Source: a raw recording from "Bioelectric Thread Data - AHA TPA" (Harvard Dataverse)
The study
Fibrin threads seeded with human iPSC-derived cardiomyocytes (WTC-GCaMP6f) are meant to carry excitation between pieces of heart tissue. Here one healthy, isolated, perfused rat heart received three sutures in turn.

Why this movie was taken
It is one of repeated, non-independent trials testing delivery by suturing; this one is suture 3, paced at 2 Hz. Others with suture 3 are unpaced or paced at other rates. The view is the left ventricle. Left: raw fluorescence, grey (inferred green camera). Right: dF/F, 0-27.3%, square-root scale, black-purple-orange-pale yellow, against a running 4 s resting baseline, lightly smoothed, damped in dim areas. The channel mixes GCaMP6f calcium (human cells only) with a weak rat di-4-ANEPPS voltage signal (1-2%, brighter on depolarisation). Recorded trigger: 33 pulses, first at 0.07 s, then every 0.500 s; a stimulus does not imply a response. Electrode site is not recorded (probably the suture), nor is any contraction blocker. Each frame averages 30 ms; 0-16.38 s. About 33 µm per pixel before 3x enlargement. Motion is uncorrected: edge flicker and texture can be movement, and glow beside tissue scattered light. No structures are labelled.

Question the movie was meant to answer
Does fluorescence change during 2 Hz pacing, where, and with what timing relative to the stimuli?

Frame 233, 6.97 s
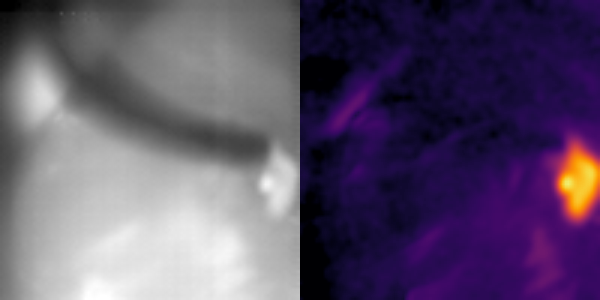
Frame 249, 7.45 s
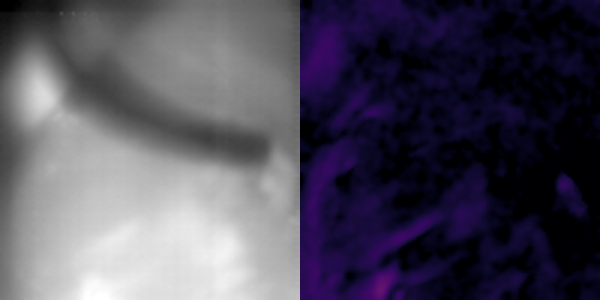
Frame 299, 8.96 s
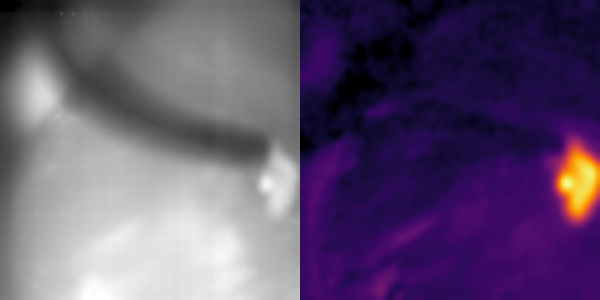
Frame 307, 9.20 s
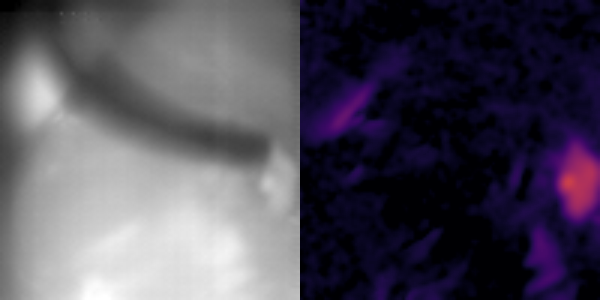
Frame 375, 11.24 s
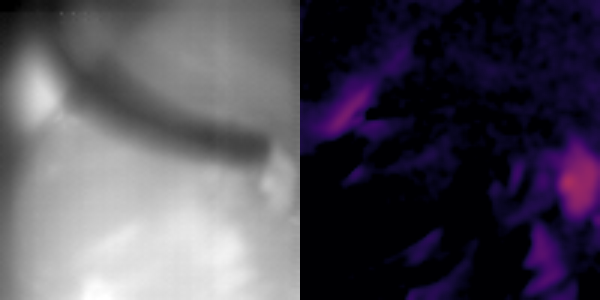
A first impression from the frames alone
Capture switches from 3:2 to sustained 2:1 and back at fixed 2 Hz, although every first beat follows the same 1.0 s pause. Seen: the graft answers two of three pulses until 6.07 s, then only alternate pulses from 6.57 to about 11 s, then answers 11.57 and 12.07 s again. Inference: in both regimes the first beat of a group follows one missed pulse, so its preceding interval is about 1.0 s either way. Yet the next pulse, 0.5 s later, is answered in 3:2 and missed five times running in 2:1. Simple restitution that depends only on the last interval therefore cannot explain the switch. A slower variable is needed, such as sodium or calcium loading, pacing memory, drifting temperature or perfusion, or changing electrode contact. GCaMP reports neither membrane voltage nor stimulus strength, so the cause stays open.

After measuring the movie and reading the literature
Human graft keeps changing which pulses it answers
In both recordings of one human heart-cell thread on one rat heart, paced steadily at two pulses per second, the thread kept changing which pulses it answered even though the rest before the deciding pulse was nearly the same, so the last interval alone does not explain it and the cause remains untested.

Untested first: stimulus strength was not recorded and graft voltage not measured, so what moves capture cannot be settled here.

What is seen is firm. The human graft answers two of three pulses four times, alternate pulses from 6.57 to 10.57 s, then groups of two, three and two. None of 11 scored misses has a response anywhere in the visible graft; 20 of 20 captured pulses do. The repeat at 2 Hz also changes ratio, so 2 of 2 movies do, from one suture in one heart.

The first reader's main argument survives. Across both movies, 12 captured second pulses come 399-413 ms after local activation and 11 missed ones 400-415 ms. A fixed threshold on the last interval does not explain this, although calcium would not show small changes in action-potential length, and timing error is about 7-10 ms.

The need for a slow variable is weaker. Outcomes cluster in main (p 0.016) and jointly (0.004), but not in 027 alone (0.11). First-beat amplitude is slightly larger before misses in main (p 0.03, uncorrected). I infer a graft working near its capture limit, tipped by some change in threshold or excitability. Latency growth before a dropped pulse at 1.5 Hz fits.

Two outside candidates were found and neither is established. The preparation shifts in an 8.07-8.19 s sawtooth in 5 of 5 same-side movies, including the unpaced one; a perfusion device is a guess. Second pulses succeed 1/7, 4/8 and 7/8 in successive thirds (null p 0.02), but the relative-offset test is 0.32 and there are two exceptions. Host phase separates 3/14 from 9/9 (null p 0.01), but 2:1 itself nearly freezes that phase. Latency, tested afterwards as an independent readout, supports neither consistently.

Could processing have made it? Missed transients are plain in the raw panel, so the dF/F baseline, smoothing and excerpting cannot have produced them. Frames are 30 ms averages; halving the frames shifts latency by 7-10 ms in the 2 Hz movies and no near-duplicate graft frames were found. The flat projection and field edge can hide block elsewhere in the thread, and the file start cuts one group in 027.

The nearest opened paper, PMC12477673, reports coupling ratios changing beat to beat at a regular host interval. Left as new is a pulse-by-pulse record at fixed electrical rate with matched local recovery: a new case of a known kind. The dataset record does not report it, and no source paper was found.

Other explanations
Fixed threshold on the last interval: disfavoured by 12 v 11 second pulses at overlapping local recovery. Not excluded: voltage-duration changes unseen by calcium, or differences under about 10 ms. About 10%.

Chance near a fixed threshold: clustering joint p 0.004 is against it, but 027 alone gives 0.11. About 15%.

Intrinsic slow variable (ion loading, memory): no direct measure; about 25%. First-beat amplitude differs slightly in main, in its favour or a consequence of more rest.

Electrode contact or stimulus strength: not logged; overlaps with (a).

Host field, electrotonic or stretch effect: overlaps with (b).

Block inside the visible graft: 0 of 11 misses show a partial response. Block out of view is not excluded.

Artefact: see full report; excluded for the missed transients, not for few-millisecond timing.

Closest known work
Nearest: PMC12477673 (opened at passages), human engineered tissue acutely placed in perfused rabbit heart. Same: ratio changing beat to beat between 1:1 and 2:1 at regular host interval; one Wenckebach-like case; 2:1 capture in some tissues paced at 2.9-3.3 Hz. Differs: the changing ratios are to the host beat, not a fixed-rate electrode. What is left as new: the pulse-by-pulse 3:2/4:3/2:1 record with matched local recovery, in one suture.

PMC5832261 (opened at passages): computational action-potential memory; cites Hall 1999 and Yehia 1999 on hysteresis and bistability between 1:1 and 2:1 (those not opened). Differs: simulation, no graft.

PMC4498815 (opened at passages): GCaMP3 human grafts in rat hearts; intramyocardial grafts follow up to 5-6.5 Hz, patches uncoupled. No capture sequence in passages read.

PMC6004416 (opened at passages): cardiomyocyte fibrin microthreads; beating and conduction velocity, no capture sequence in passages read.

PMC6301915 (abstract opening only): local geometry changes stimulus threshold and refractory period.

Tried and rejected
Recovery after the preceding beat as the switch: overlapping values, 12 v 11 pulses.
Partial response at misses: 0 of 11; 20 of 20 captured pulses as positive control.
Host phase as sole determinant: 3 of 14 captured inside the failing window; in 024 similar phase gives 156 and 180 ms latency. Re-running the phase clock under a latent-state null gave two-sided p 0.03.
8.1 s cycle as sole determinant: two exceptions, relative-offset test 0.32.
Latency against either candidate: first beats in main p 0.10 (cycle) and 0.07 (phase); first beats in 027 0.67 and 0.52; short-interval beats in main 0.49 and 0.69, in 027 0.015 and 0.78, in 024 0.12 and 0.004, where time gives 0.001. No consistent support.
The first fixed graft mask fell on other tissue in 018, 019 and 028; 019 was retested over its own suture loop.

